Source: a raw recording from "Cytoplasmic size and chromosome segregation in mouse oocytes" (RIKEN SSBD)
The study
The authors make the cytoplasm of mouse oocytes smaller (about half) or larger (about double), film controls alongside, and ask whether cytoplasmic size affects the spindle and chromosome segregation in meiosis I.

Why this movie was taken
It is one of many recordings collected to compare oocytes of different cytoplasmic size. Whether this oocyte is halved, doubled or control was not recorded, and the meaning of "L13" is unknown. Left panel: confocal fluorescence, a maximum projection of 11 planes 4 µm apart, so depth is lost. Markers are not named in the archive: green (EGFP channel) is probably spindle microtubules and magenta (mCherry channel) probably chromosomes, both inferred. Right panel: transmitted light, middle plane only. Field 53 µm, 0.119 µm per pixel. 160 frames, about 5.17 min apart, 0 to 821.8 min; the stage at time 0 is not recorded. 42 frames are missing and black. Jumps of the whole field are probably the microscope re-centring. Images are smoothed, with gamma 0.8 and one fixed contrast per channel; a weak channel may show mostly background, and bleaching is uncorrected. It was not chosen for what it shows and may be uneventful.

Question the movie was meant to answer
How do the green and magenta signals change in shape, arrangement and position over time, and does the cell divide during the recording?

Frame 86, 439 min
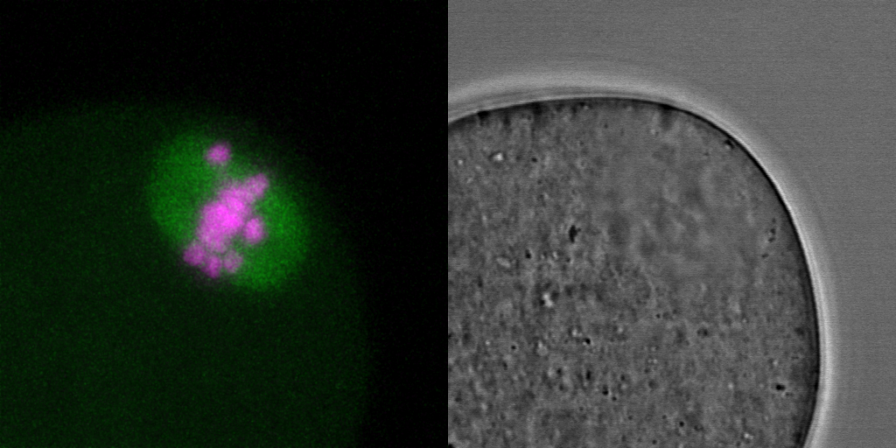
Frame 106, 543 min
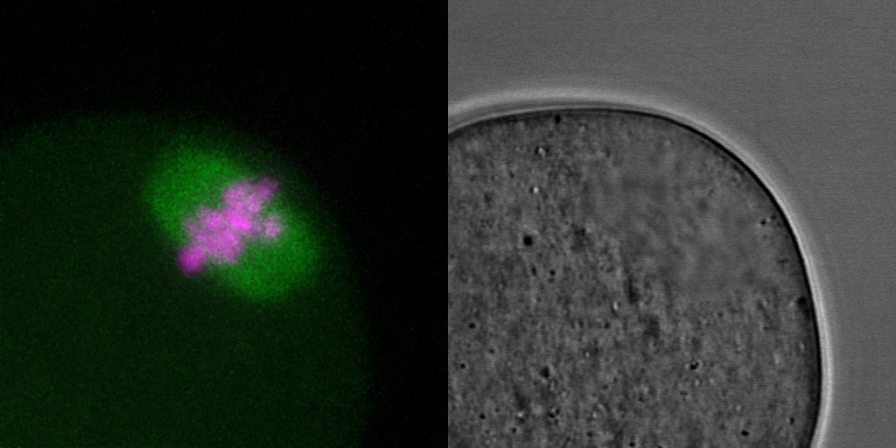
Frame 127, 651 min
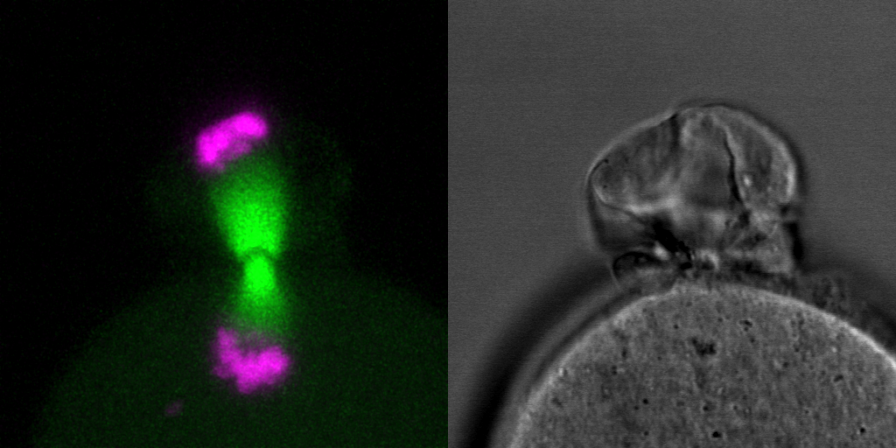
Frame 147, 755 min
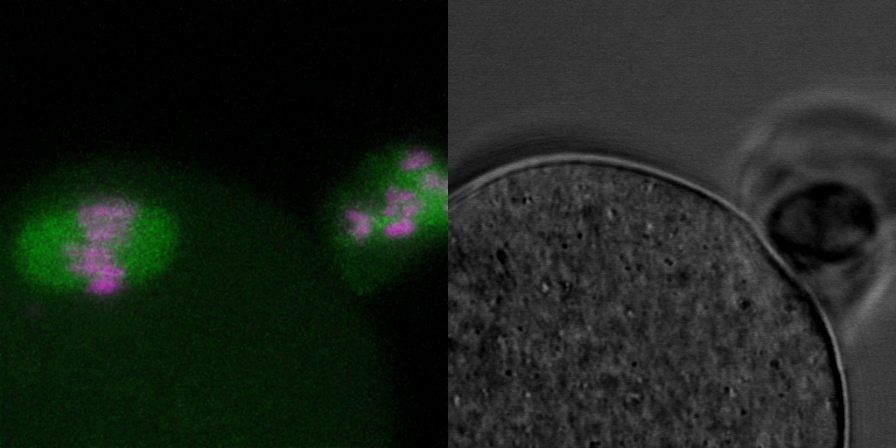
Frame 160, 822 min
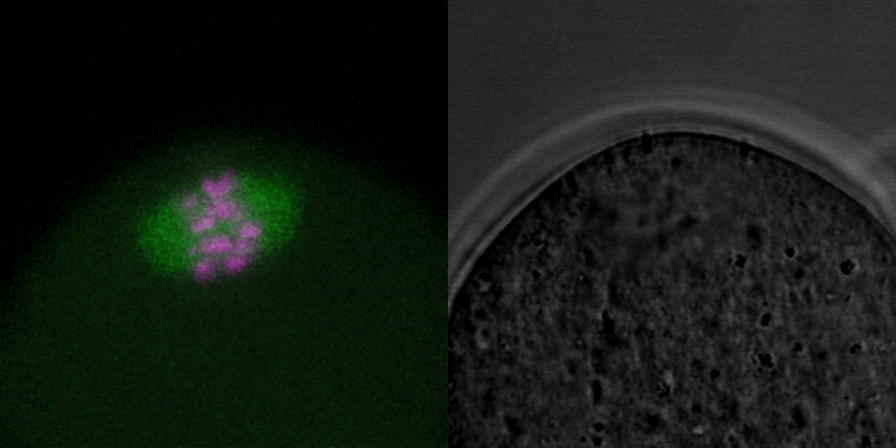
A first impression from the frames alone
Anaphase starts parallel to the cortex, which furrows over the spindle middle and bulges on both flanks before one side wins and the spindle swings upright. Seen: homologues separate between 584 and 594 min with the spindle about 11 µm from the cortex and parallel to it. The cortex is notched over the spindle midzone at 594 min. Bulges flank the cleft at 605-610 min, one much larger. By 631 min the spindle is nearly perpendicular to the oocyte surface and only one protrusion remains. Established: mouse meiosis I spindles usually have one pole at the cortex, and parallel spindles risk a near-equal division unless one pole is anchored and driven outward (PMC6168559). Inference: two competing protrusions are resolved into one during anaphase, so division asymmetry is decided after chromosome separation. This would be a late rescue of polarity and may depend on cytoplasmic size, because cortex distance and spindle length scale differently.

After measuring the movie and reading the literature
Egg divides lying flat, then swings upright
In one mouse egg cell the chromosomes began to separate parallel to the cell edge, the edge rose on both sides of a cleft, and within about 25 minutes one bulge remained and the division machinery stood upright, making a small polar body.

Three tests that the wider claim needs could not be run: 3D positions of poles and membrane, actin or myosin imaging, and comparison of labelled size groups. What follows describes one oocyte, L13.

The first reader's description holds. Through late metaphase the spindle lay almost parallel to the nearby cortex: its axis was 83-90 degrees from the local radius and its centre about 10 um from the cell contour. At 594 min the chromosome sets were 10.4 um apart and still parallel to the surface, and transmitted light shows a notch over the spindle middle with a rise on each side. At 605 min the sets were 19.2 um apart, still near-parallel, under two lobes divided by a cleft. The green outline confirms this cleft independently, at 2.75 um against 0.5-0.7 um before anaphase, though it does not confirm the notch at 594 min. Five minutes later the angle was 37 degrees with the separation unchanged. By 631 min the spindle was perpendicular, and one protrusion became the polar body.

Projection and single-plane imaging limit this. They cannot readily create the cleft in both channels, and in-plane turning of the oocyte cannot change an angle taken against the local surface. They could hide a pole already closer to out-of-plane cortex, or place a chromosome set outside a lobe that it had in fact entered.

The interpretation is only partly supported. Poles were equally close to the surface up to frame 113, but at 114 the later winner was 1.8 um nearer, reversing at 116. Competition, forces and 'rescue' were not observed. L13's radius is near 30 um against 36 um for L5, but groups are unlabelled. Only one other movie shows anaphase I. In L42 the axis also turned, from about 78 to 16 degrees (poor circle fits), but only one lobe was seen and one pole was closer beforehand. So two bulges occur in 1 of 2 filmed anaphases. L5 did not divide and L35's anaphase is missing.

The literature makes this largely familiar. In meiosis II, a furrow between two protrusions, rotation and collapse of one are described in detail (PMC8448345; PMC3179692). In meiosis I, near-cortical non-perpendicular spindles furrow early on one side and divide unequally if one pole becomes anchored after anaphase begins (PMC6168559). That paper leaves open whether protrusion precedes spindle entry in meiosis I. What remains new is a two-lobed, meiosis-II-like stage in one meiosis I oocyte. Of the source paper only the abstract could be checked.

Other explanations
1. One pole was already nearer the cortex, perhaps out of plane, so the outcome was preset (about 0.35; compatible with the best explanation as to sequence). For: defocused lobes and focus drift; 5.0 against 6.8 um at frame 114, and L42 biased at frames 101-103. Against: no steady bias at 95-113 and reversal at 116.
2. Whole-oocyte rotation mimics the swing (about 0.05). In-plane turning cannot change the spindle-to-radius angle; separation did not foreshorten at 118-119. Tilt about another axis could add to it.
3. The second bulge is only the shoulder of a furrow or an optical effect (about 0.15). Against: the cleft and both sides appear in the green outline at 118 as well as in transmitted light. For: the outline at 116 does not show it; one oocyte only.
4. Small cytoplasm causes parallel anaphase (not testable, about 0.15). L13's local radius is about 30 um and L5's about 36 um. L5's spindle also lies along the cortex at some metaphase frames, which speaks against a purely size-specific geometry.

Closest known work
PMC6168559 (opened): nearest. Untreated mouse meiosis I. Non-perpendicular spindles have the midzone 7.1 um from the cortex at anaphase onset, furrow early and only on the near side, and divide near-symmetrically unless one pole anchors after anaphase onset; then migration and protrusion give asymmetry (n = 13, Fig. 8f caption). Same: one-sided early furrow, post-anaphase decision, asymmetric outcome. Differs: no two protrusions described for meiosis I in the passages read; it says it is unknown whether protrusion precedes spindle entry there. It says some findings have a parallel metaphase I spindle that rotates 90 deg after anaphase, citing Elbaz 2010 (not opened).
PMC8448345 (opened): meiosis II. Furrow over the central spindle, two protrusions, rotation, one collapses; a model of symmetry breaking by noise. Same sequence, different division.
PMC3179692 (opened): meiosis II. One-sided midzone furrow plus cap protrusion rotates the spindle.
PMC7341875 (opened): meiosis I. Slow, long spindles furrow before protrusion and give large polar bodies; no two-bulge rotation in the passages read.
PMC3690527 (opened): two cortical protrusions in anaphase II; in meiosis I a cap over the segregated homologues and one protruding polar body.
Left as new: only the two-lobed stage in one meiosis I oocyte.

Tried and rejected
- Size effect on spindle orientation: groups unlabelled, local-arc radii only, one other visible anaphase. Dropped.
- Late polarity decision as a general claim: L42 does not support it. Its left pole was already nearer at frames 101-103 (4.7-5.3 against 8.8-10.4 um), and only one lobe was seen.
- Notch at 594 min from the green outline: not confirmed.
- Chromosome k-means axis before separation follows the metaphase plate, so only the green axis was used there.
- L42 body-circle fits after frame 104 were poor (rms 5-8 um) because a neighbouring cell touches it; its angles are approximate. L13's fixed-radius fits were also poor at 118 and 120 (rms 3.3 and 7.4 um), but the free-fit angles agree.

